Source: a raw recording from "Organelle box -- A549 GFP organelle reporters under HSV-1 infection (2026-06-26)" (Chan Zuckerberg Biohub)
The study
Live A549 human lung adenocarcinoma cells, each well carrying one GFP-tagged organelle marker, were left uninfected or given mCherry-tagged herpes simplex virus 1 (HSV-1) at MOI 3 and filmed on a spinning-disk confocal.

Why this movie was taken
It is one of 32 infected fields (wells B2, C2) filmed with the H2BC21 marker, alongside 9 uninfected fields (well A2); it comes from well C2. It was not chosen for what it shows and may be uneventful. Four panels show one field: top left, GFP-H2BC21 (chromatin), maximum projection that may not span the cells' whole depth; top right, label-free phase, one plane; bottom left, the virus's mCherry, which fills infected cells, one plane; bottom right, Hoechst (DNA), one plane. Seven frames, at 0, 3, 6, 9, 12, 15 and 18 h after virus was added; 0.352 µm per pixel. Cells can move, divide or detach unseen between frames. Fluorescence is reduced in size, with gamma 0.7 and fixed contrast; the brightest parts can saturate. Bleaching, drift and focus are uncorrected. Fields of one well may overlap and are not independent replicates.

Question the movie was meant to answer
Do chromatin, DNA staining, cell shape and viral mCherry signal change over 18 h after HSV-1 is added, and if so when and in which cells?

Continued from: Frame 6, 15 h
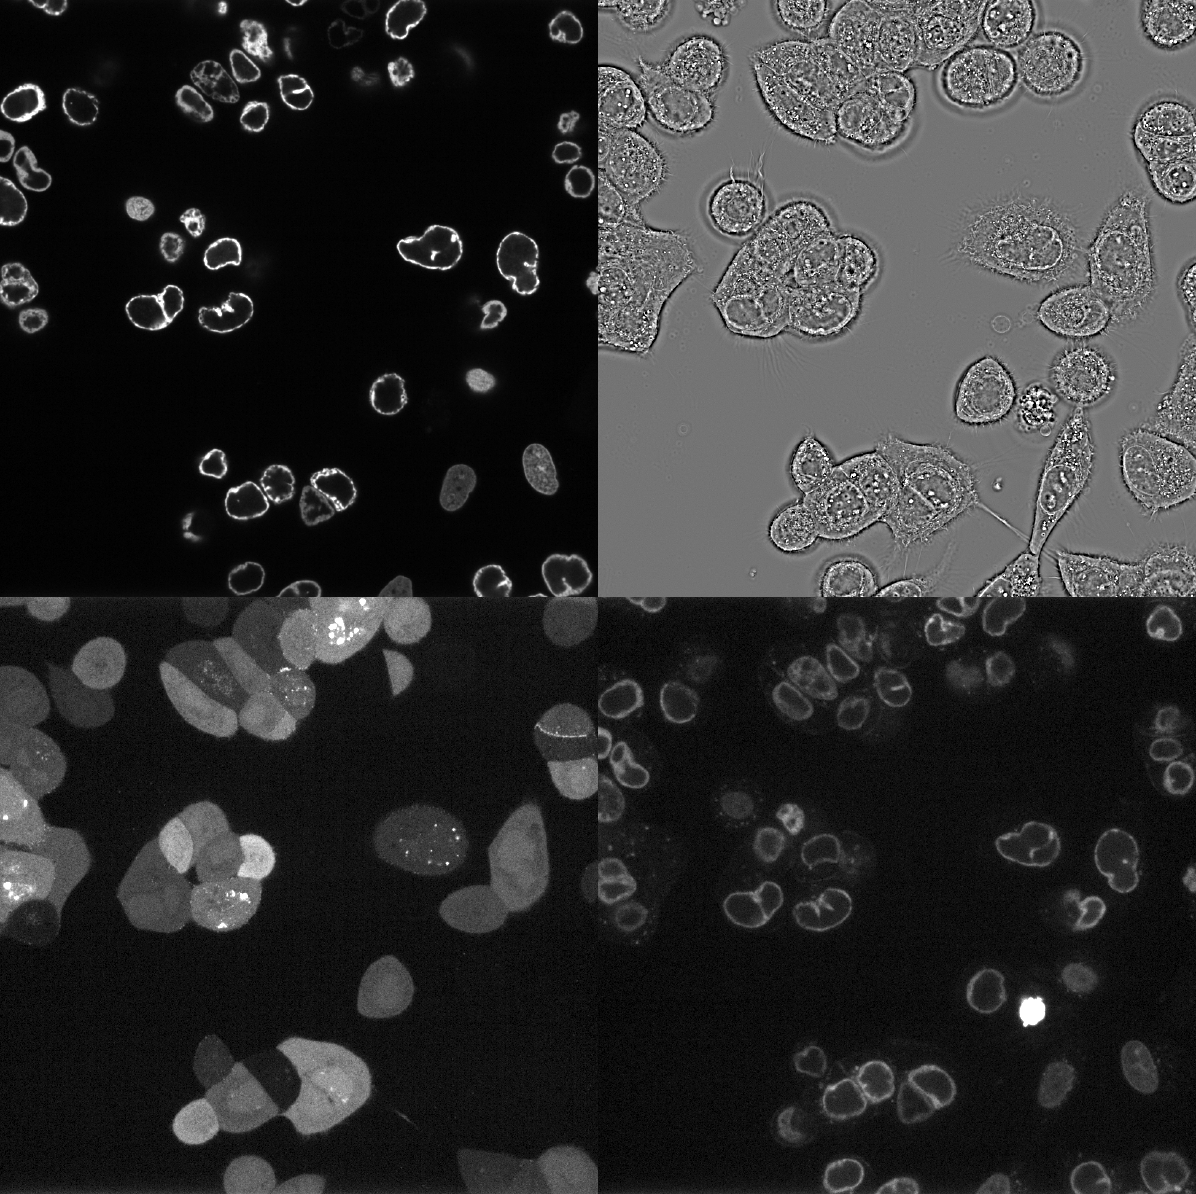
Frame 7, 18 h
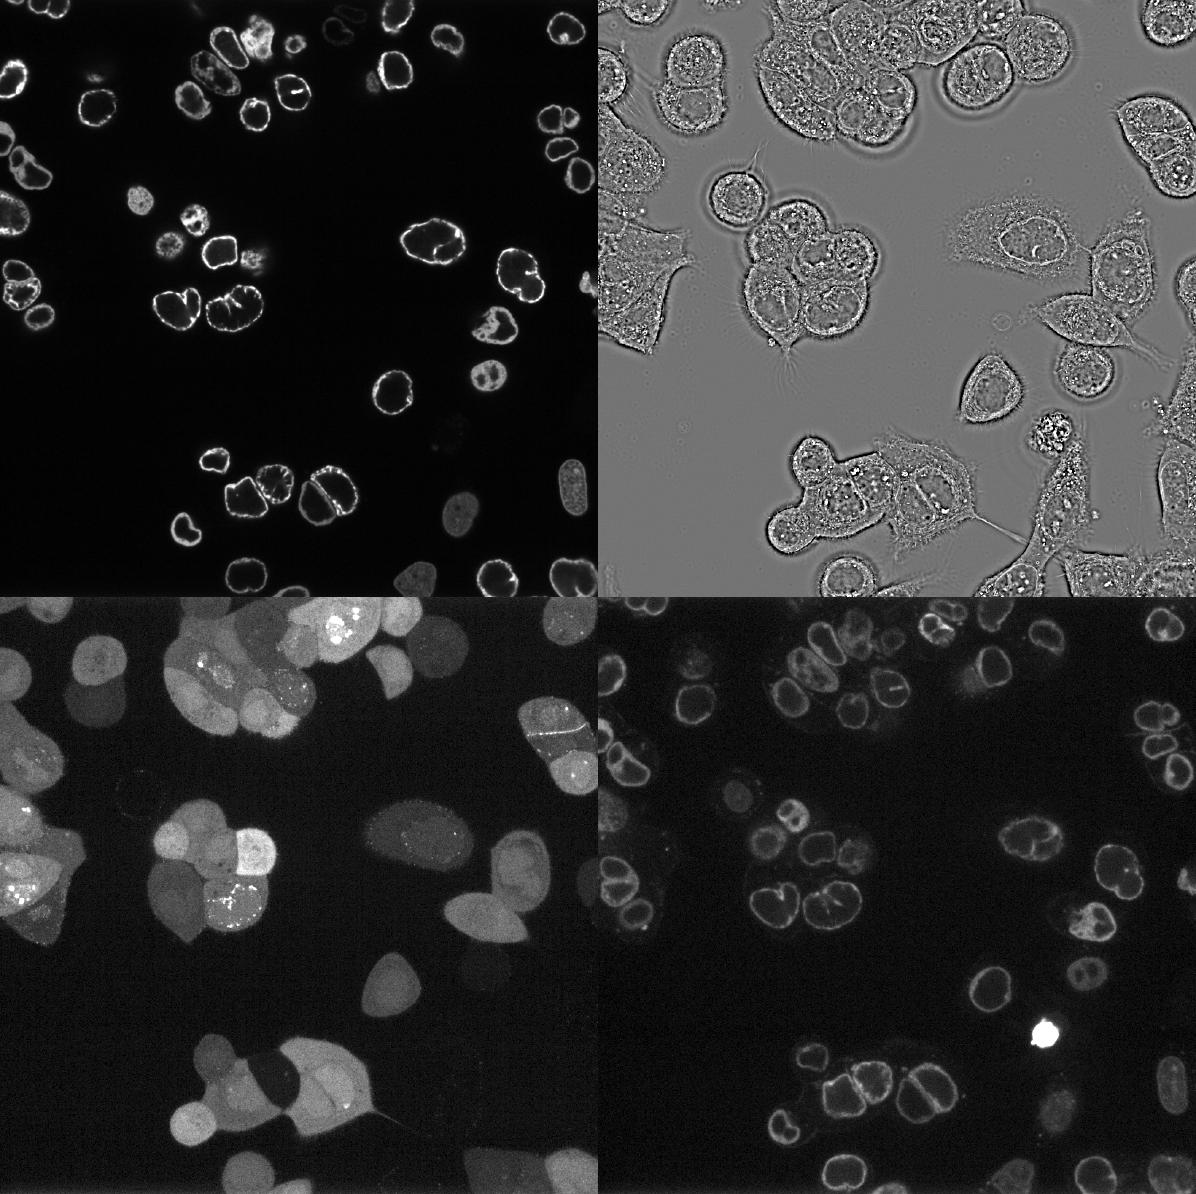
Infection is reaching some of the last holdouts while the early-infected nuclei change little. The rounded cell just above the Hoechst-bright dead body had filled chromatin and no mCherry at 15 h. Its nucleus now has several separate hollows in both H2B and Hoechst, with mCherry barely above background. This weakens my reading of its rounding as stress; it may have been an early effect of infection.

In the lower cluster, two abutting nuclei seem to share one bright mCherry cell. The second, still mottled at 15 h, is now a thin-walled shell, so compartments can probably expand on different schedules even in shared cytoplasm. The dim neighbour stays dim despite its cleared nucleus, now crossed by chromatin spokes.

The mCherry line at the right-edge contact persists, favouring a stable junctional accumulation, though overlap remains possible. At least three textured nuclei still lack clear mCherry. Most infected cells remain attached, so widespread lysis is not evident by 18 h.

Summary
HSV-1 turns the host nucleus into a site for copying viral DNA, while its reporter reports viral gene expression. At 0 h, these A549 cells were mostly flat, with evenly filled nuclei and no detectable mCherry. By 3 h several had drawn in, and one cell at the field's edge was already faintly mCherry-positive with a nucleus starting to clear. By 6 h many cells had rounded, mCherry was faint in about a dozen, and H2B and Hoechst were displaced together to the rim of many nuclei. The hollows are probably replication compartments, although no viral marker identifies them directly. At 9 h many had merged into single cavities and mCherry was widespread. From 12 to 18 h slower cells joined, their nuclei often opening through separate hollows divided by chromatin, while puncta grew in some bright cells. By 18 h most nuclei were chromatin shells, but a few remained textured without clear cytoplasmic mCherry. Infected cells gathered into tight groups yet mostly stayed attached. One cell with an abnormal nucleus at 0 h blebbed by 6 h, probably dying.

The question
Yes, for most cells. Chromatin and Hoechst pattern change together, in one nucleus by 3 h and in many from 6 h. By a strict test (nuclear centre less than half as bright as the rim in H2B), about 12% of nuclei were cleared at 6 h, 28% at 9 h and 55 to 59% from 12 to 18 h. mCherry covers about 2% of the field at 3 h, 11% at 6 h, 24% at 9 h and 40% at 18 h, but very unevenly between cells. Rounding begins by 3 to 6 h, before detectable mCherry in many cells, and also occurs in cells with textured nuclei. Three uninfected fields show no mCherry and essentially no such clearing; their cells keep spreading and dividing, while two other infected fields, one from another well, repeat this field's changes. Clearing, reporter and the general rounding are therefore tied to the infected wells, though the cause of any one cell's rounding or death is not. Hoechst also dims in uninfected fields, so bleaching or dye loss probably contributes to the dimming. Three-hour gaps limit timing and tracking.

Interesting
1. Nuclear clearing and mCherry are uncoupled. A lower-cluster cell is hollowed at 6 h without detectable mCherry, becomes dim by 9 h and then hardly changes to 18 h, while its neighbour's signal rises several-fold. In other HSV-1 work, expression scales with how many genomes start infection (PMC5161387), so few active genomes, or a reporter-defective one, could explain it. The mismatch is clear, its cause is not. Stain ICP8 and viral transcripts, and film more often.

2. Two abutting nuclei apparently sharing one mCherry-bright cell from 6 h clear at different times: one by 9 h, the other between 15 and 18 h. Most compartments are known to start from single incoming genomes (PMC6546242), so each nucleus may depend on its own. I am moderately sure, since a hidden boundary or an early local fusion is possible. A membrane marker and labelled viral genomes would test this.

3. mCherry lines a right-edge cell contact at 15 and 18 h, and faint specks outline a rounded, textured, otherwise mCherry-negative cell at 18 h. Viral or cellular material may collect at surfaces. The pattern is visible, but this interpretation is weak. Surface staining for glycoprotein and capsid, with z-stacks, would help.

